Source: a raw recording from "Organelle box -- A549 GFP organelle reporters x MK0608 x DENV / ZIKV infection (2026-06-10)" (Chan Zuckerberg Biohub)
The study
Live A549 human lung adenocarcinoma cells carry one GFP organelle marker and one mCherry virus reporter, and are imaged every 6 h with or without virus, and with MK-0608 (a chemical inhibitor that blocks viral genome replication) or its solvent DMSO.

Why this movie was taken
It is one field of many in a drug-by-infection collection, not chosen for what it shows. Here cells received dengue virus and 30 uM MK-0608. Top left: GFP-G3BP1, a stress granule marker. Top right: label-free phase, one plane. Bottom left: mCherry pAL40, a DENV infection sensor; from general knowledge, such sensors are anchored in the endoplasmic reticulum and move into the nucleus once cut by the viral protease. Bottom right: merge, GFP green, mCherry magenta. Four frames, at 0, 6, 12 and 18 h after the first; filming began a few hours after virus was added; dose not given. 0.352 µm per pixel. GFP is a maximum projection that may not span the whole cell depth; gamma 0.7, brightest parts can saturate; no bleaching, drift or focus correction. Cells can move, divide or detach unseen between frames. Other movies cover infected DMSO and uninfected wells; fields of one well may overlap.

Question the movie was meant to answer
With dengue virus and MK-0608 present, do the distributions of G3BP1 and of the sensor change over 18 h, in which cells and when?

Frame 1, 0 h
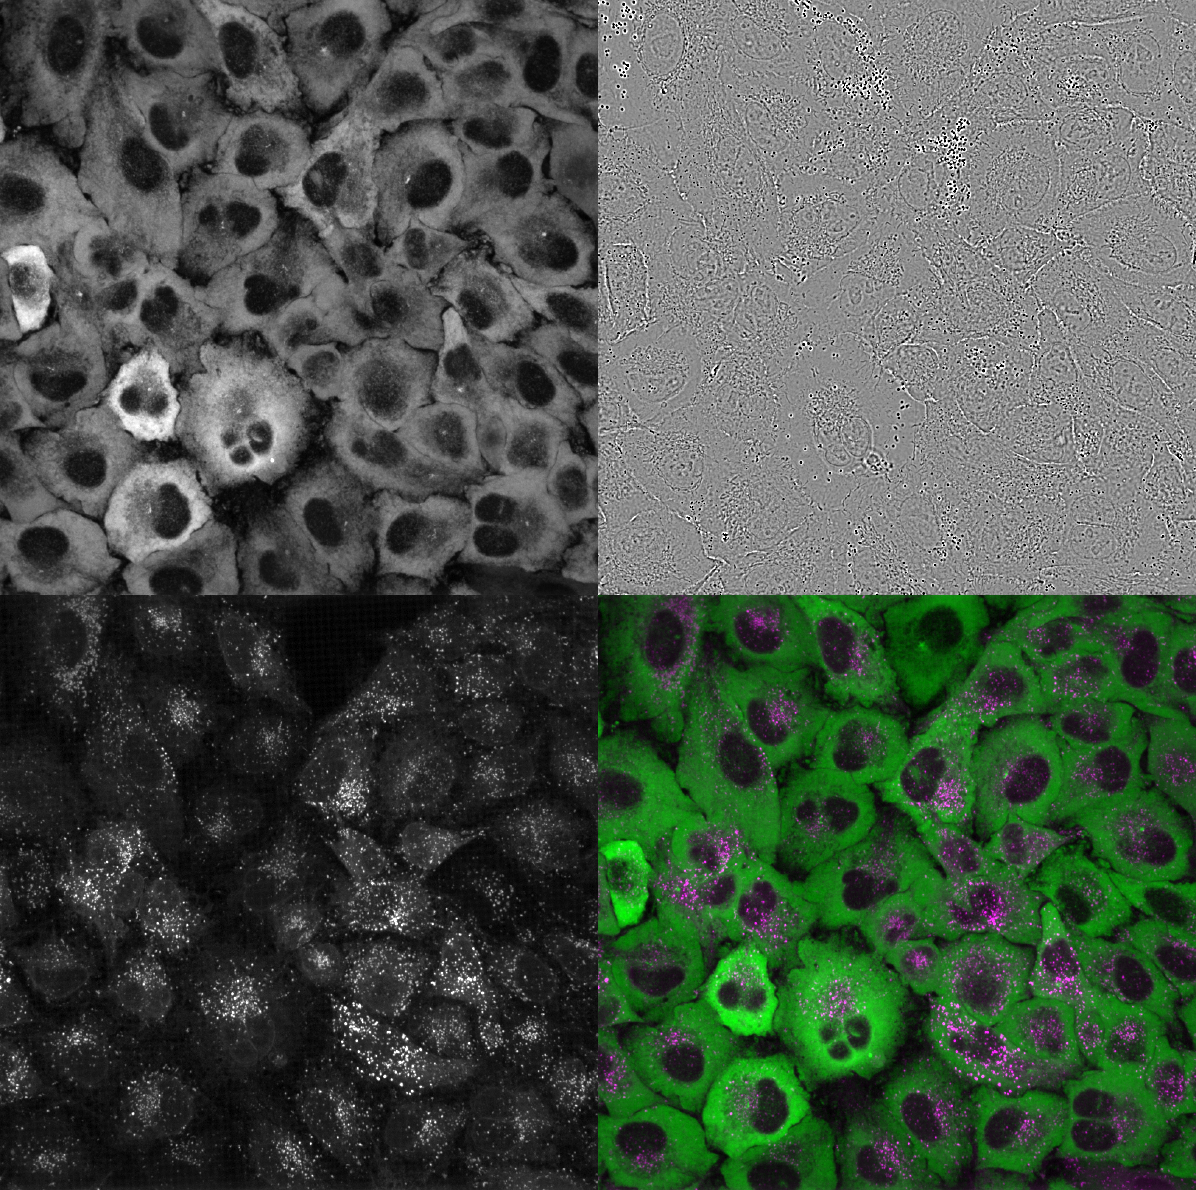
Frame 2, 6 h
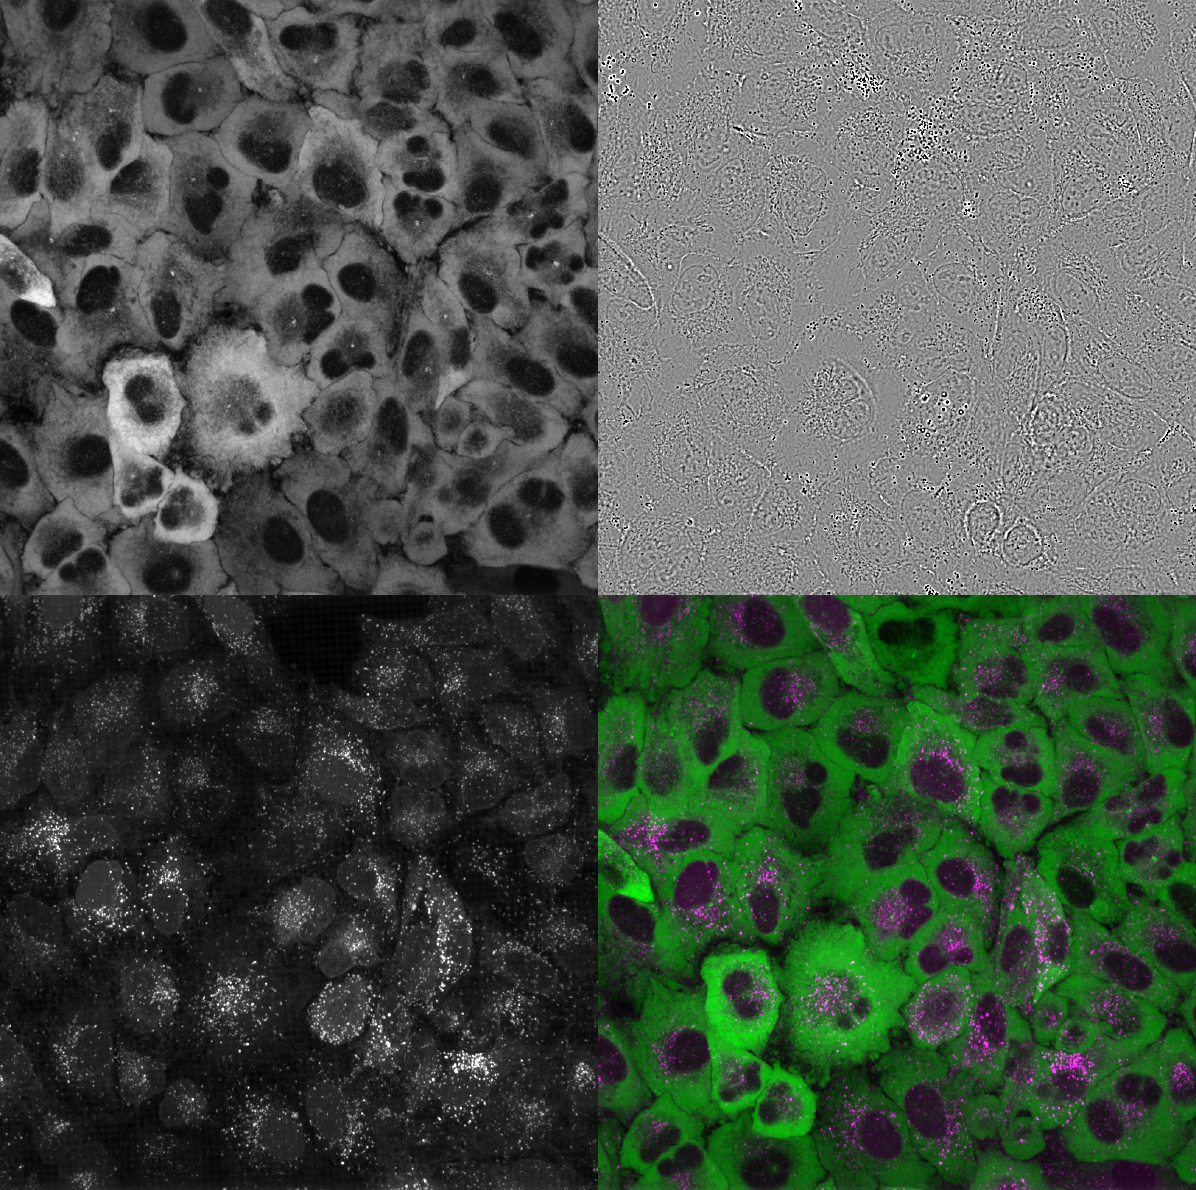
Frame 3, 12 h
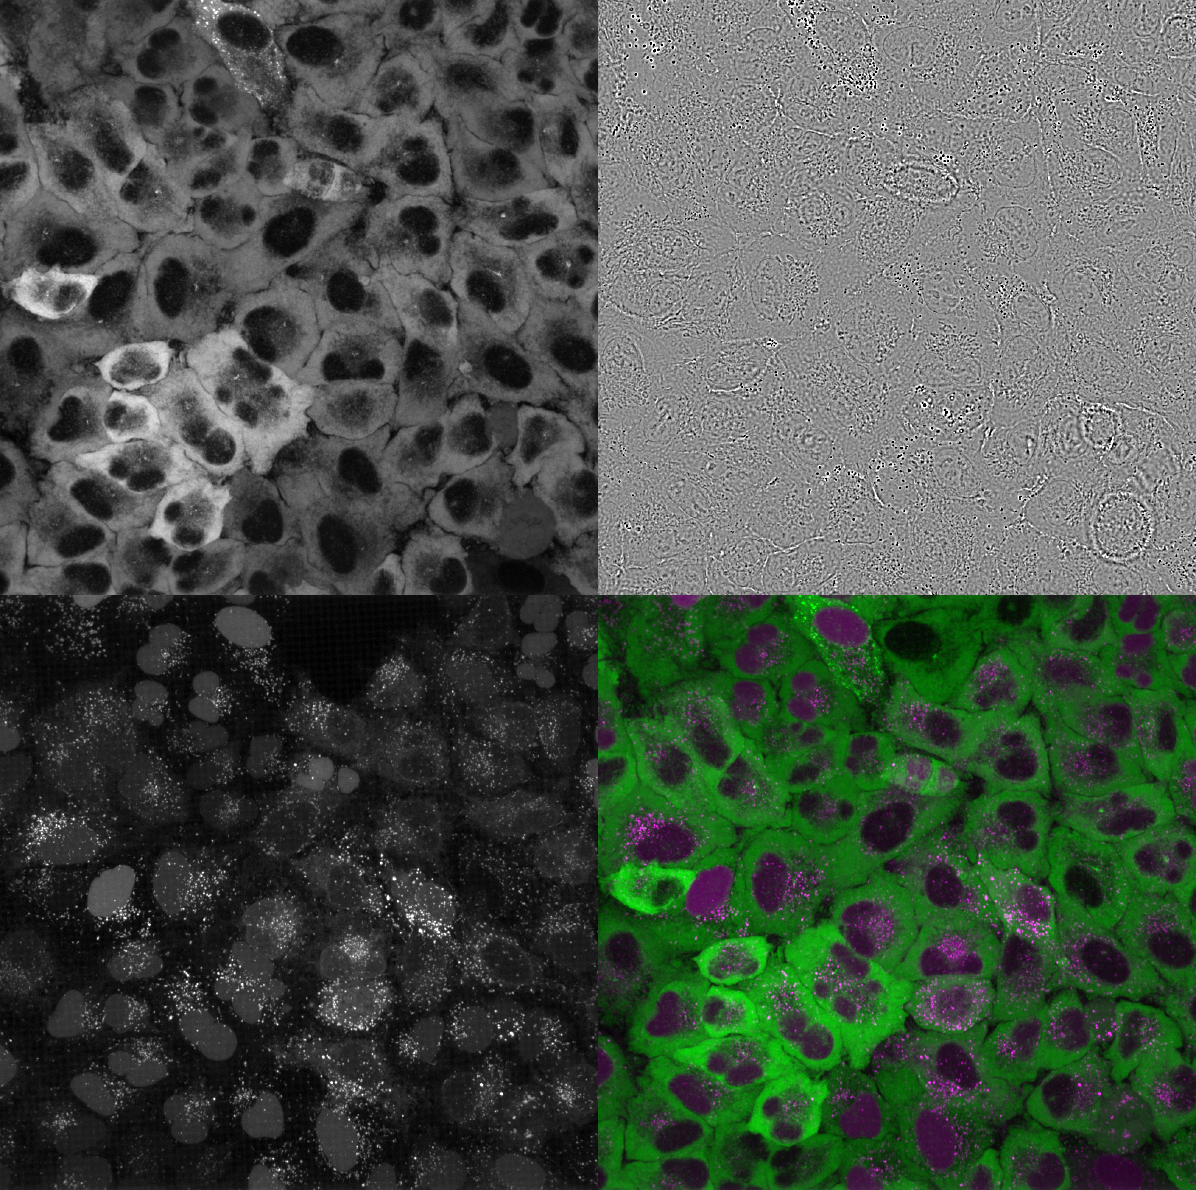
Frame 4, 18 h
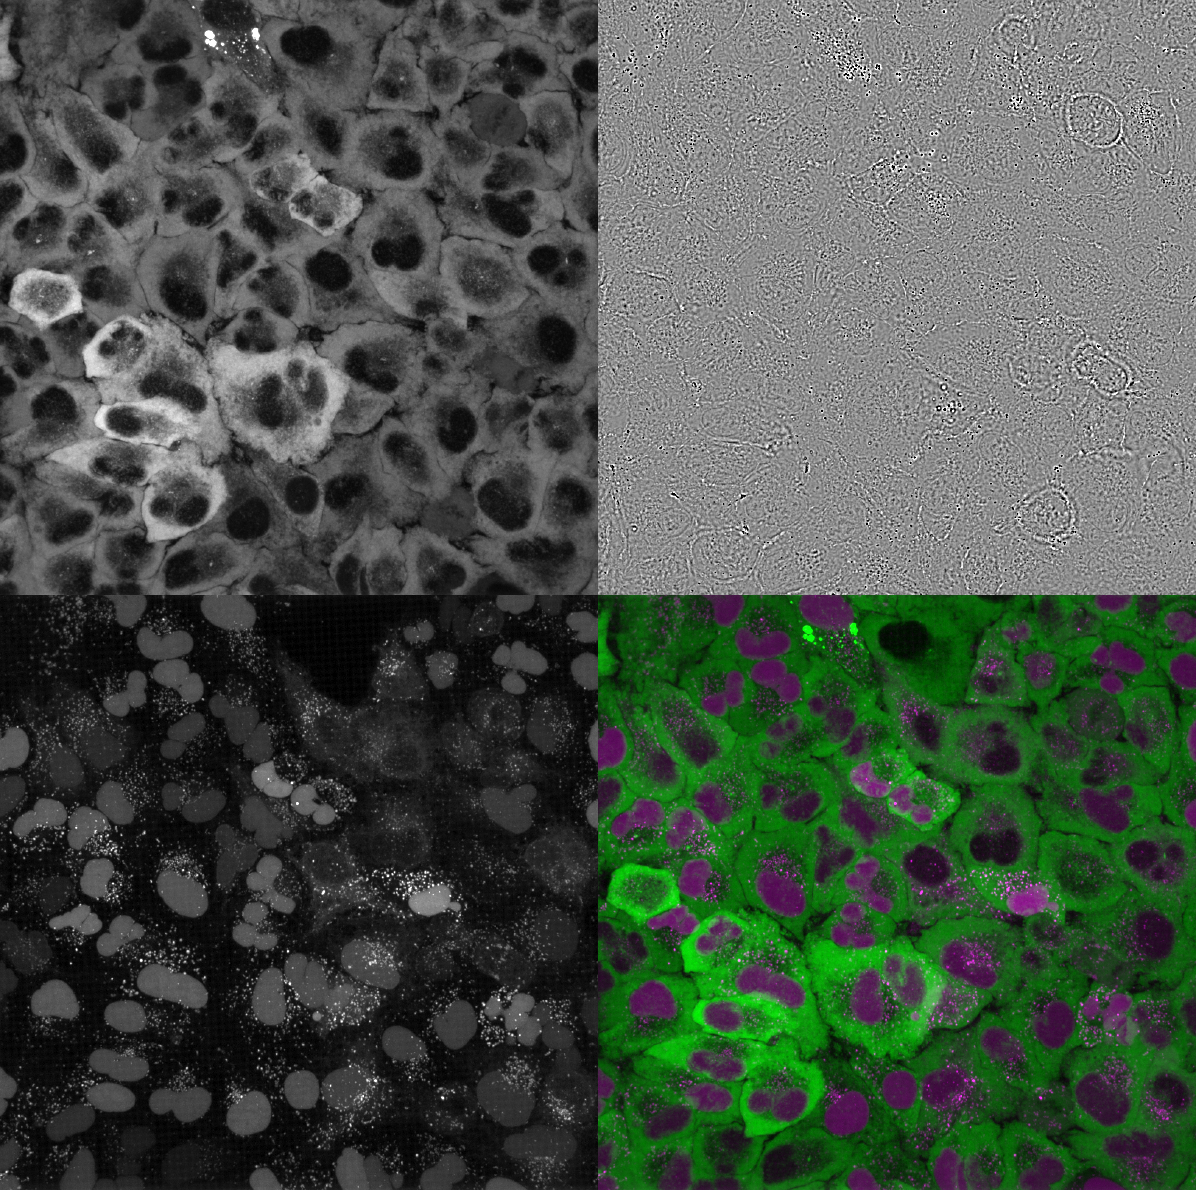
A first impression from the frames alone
Sensor release is delayed under MK-0608 but reaches the same share of cells as without drug. Seen: nuclei at least twice as bright as their cytoplasm rise from about 2% to 12, 39 and 75%, and cytoplasmic haze fades where nuclei fill. The notes' comparison gives an infected DMSO field 42% at 6 h, 57% at 12 h and 69% at 18 h, with uninfected fields at 11% or less. Established: the drug blocks genome copying, while incoming positive-strand genomes can still be translated. Inference: a small amount of protease may cut a limited sensor pool to completion, so an endpoint count saturates and hides differences in viral load. Timing and brightness would then report drug action better than the final share of positive cells.

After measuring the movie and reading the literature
Antiviral slows dengue sensor release but doesn't prevent it
In one well given dengue virus and the replication blocker MK-0608, a viral protease sensor entered cell nuclei 6 to 12 hours later than in one untreated well, yet by 18 h about four in five nuclei were positive (167 of 215), dimmer and with few stress granules nearby.

What cannot be tested comes first: one well per condition, unknown dose, no dsRNA or NS3 stain, no tracking. The delay is seen; that the drug causes it is inferred.

Dengue protease frees an ER-anchored mCherry sensor that then fills the nucleus (general knowledge). In the main movie this happens late: 3, 6, 41 and 80% of nuclei over 18 h, close to the first reader's figures. Pooling three fields of this well, MK-0608 gives 14/188, 96/210 and 167/215 at 6, 12 and 18 h, against 55/83, 75/83 and 88/98 in two DMSO fields. Uninfected cells with drug stay at 2-6%. Local crowding does not predict release in either arm, and sparse nuclei show the same gap at 6 h, 8/148 vs 52/79. Possible field overlap does not change it.

The endpoint is less clear. The automated share is 78 vs 90% (p=0.012, nuclei treated as independent) and 47 vs 80% at a strict ratio. But a shuffled by-eye score gave 33/39 vs 35/40, which are indistinguishable. A similar final share therefore survives as a yes/no statement, while brightness clearly differs (nuclear excess 24 vs 45). The reader's 69% for DMSO is probably too low, because gaps between cells look like nuclei in GFP.

The simplest account is a partial block. Published EC50s of 5-15 uM put 30 uM only a few fold above. Positive MK nuclei at 18 h match DMSO brightness at 6 h (37 vs 39), as a delay of 6-12 h predicts. DMSO plateaus by 12 h, so a late count does saturate there.

G3BP1 granules separate the arms more: 3/167 sensor-positive nuclei with MK at 18 h, 36/88 with DMSO. DMSO at 12 h has 9/75, so lateness explains part. Matching on sensor ratio still leaves MK low, 3 against 7-8 expected (p about 0.01), which fits less viral RNA. Translation of incoming genomes alone is possible and untested; late onset speaks against it (inference).

Could processing make this? GFP is a projection, so gaps and overlying cytoplasm blur nuclear masks; whether mCherry is projected is not stated, and haze above nuclei would mask weak positives. Gamma was undone and contrast is fixed. None of these predicts a drug-arm delay that is absent without virus. Six-hour sampling limits the timing, and only 3 of 15 and 2 of 11 fields were seen.

Nearest in print is a dengue NS3 sensor suppressed by 2'-C-methyladenosine (PMC5697845), then live release timing without drug (PMC9640912). What is left as new is the per-nucleus delay under MK-0608, an expected case.

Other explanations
1. Incoming genomes alone supply the protease (about 12%). For: few granules, even matched. Against: release comes mostly after 6 h of filming and still rises, while input translation should act early (inference). Needs dsRNA/NS3 stain or UV-inactivated virus; cannot be run here.

2. Dose or other difference between the two wells, not the drug (about 15%). Cannot be tested with one well each; DMSO is already slightly ahead at 0 h (>1.5: 21 vs 8%). Cell density was tested: local density does not predict release within either arm (rho -0.14 to 0.06), and among nuclei with few neighbours it is 8/148 MK vs 52/79 DMSO at 6 h, so density alone is unlikely.

3. Second-round spread gives the late positives (about 10%, overlapping). Untestable without tracking.

4. Bleaching, focus or drug effect on the sensor (<3%): uninfected MK is flat.

5. Exactly equal endpoint: neither shown nor excluded. Automated 167/215 vs 88/98 says lower; by eye 33/39 vs 35/40 says similar. The reader's DMSO 69% is probably a gap-counting error.

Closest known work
Nearest: PMC5697845 (opened): NS3-triggered Cre sensor in BHK-21; DENV-2 with 2'-C-methyladenosine gave dose-dependent sensor loss at 24 h, matching virus yield. Same: protease sensor plus a related nucleoside. Differs: bulk endpoint, no single-cell timing, other cells and compound.

PMC9640912 (opened): FlavER, an ER-anchored NLS reporter; DENV in U2OS, translocation from about 8 h, half-time per cell; cleavage rises with time, MOI and NS3; proposed for antiviral screens. No drug arm seen in the passages read.

PMC4862633 (opened): 7DMA against Zika; cites EC50 5-15 uM for flaviviruses including dengue. No such sensor.

Left as new: per-nucleus delay under MK-0608 in A549 alongside G3BP1. Not opened: PMC11203561, PMC8857493.

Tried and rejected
First GFP-hole count included gaps between cells (DMSO 55-60% at 18 h). mCherry segmentation called perinuclear haze positive (31-48% in frame 1 and uninfected cells). Final measure: GFP holes >=450 px, gaps removed; by eye it agrees on 35/39 MK and 39/40 DMSO nuclei, missing some MK positives. One sampled object was not a nucleus and was excluded. Multilobed or multinucleate cells can count more than once. My earlier draft said the final shares differ; the by-eye check did not back that, so it is narrowed. It also gave a 6-9 h shift; the data bound it only to 6-12 h.

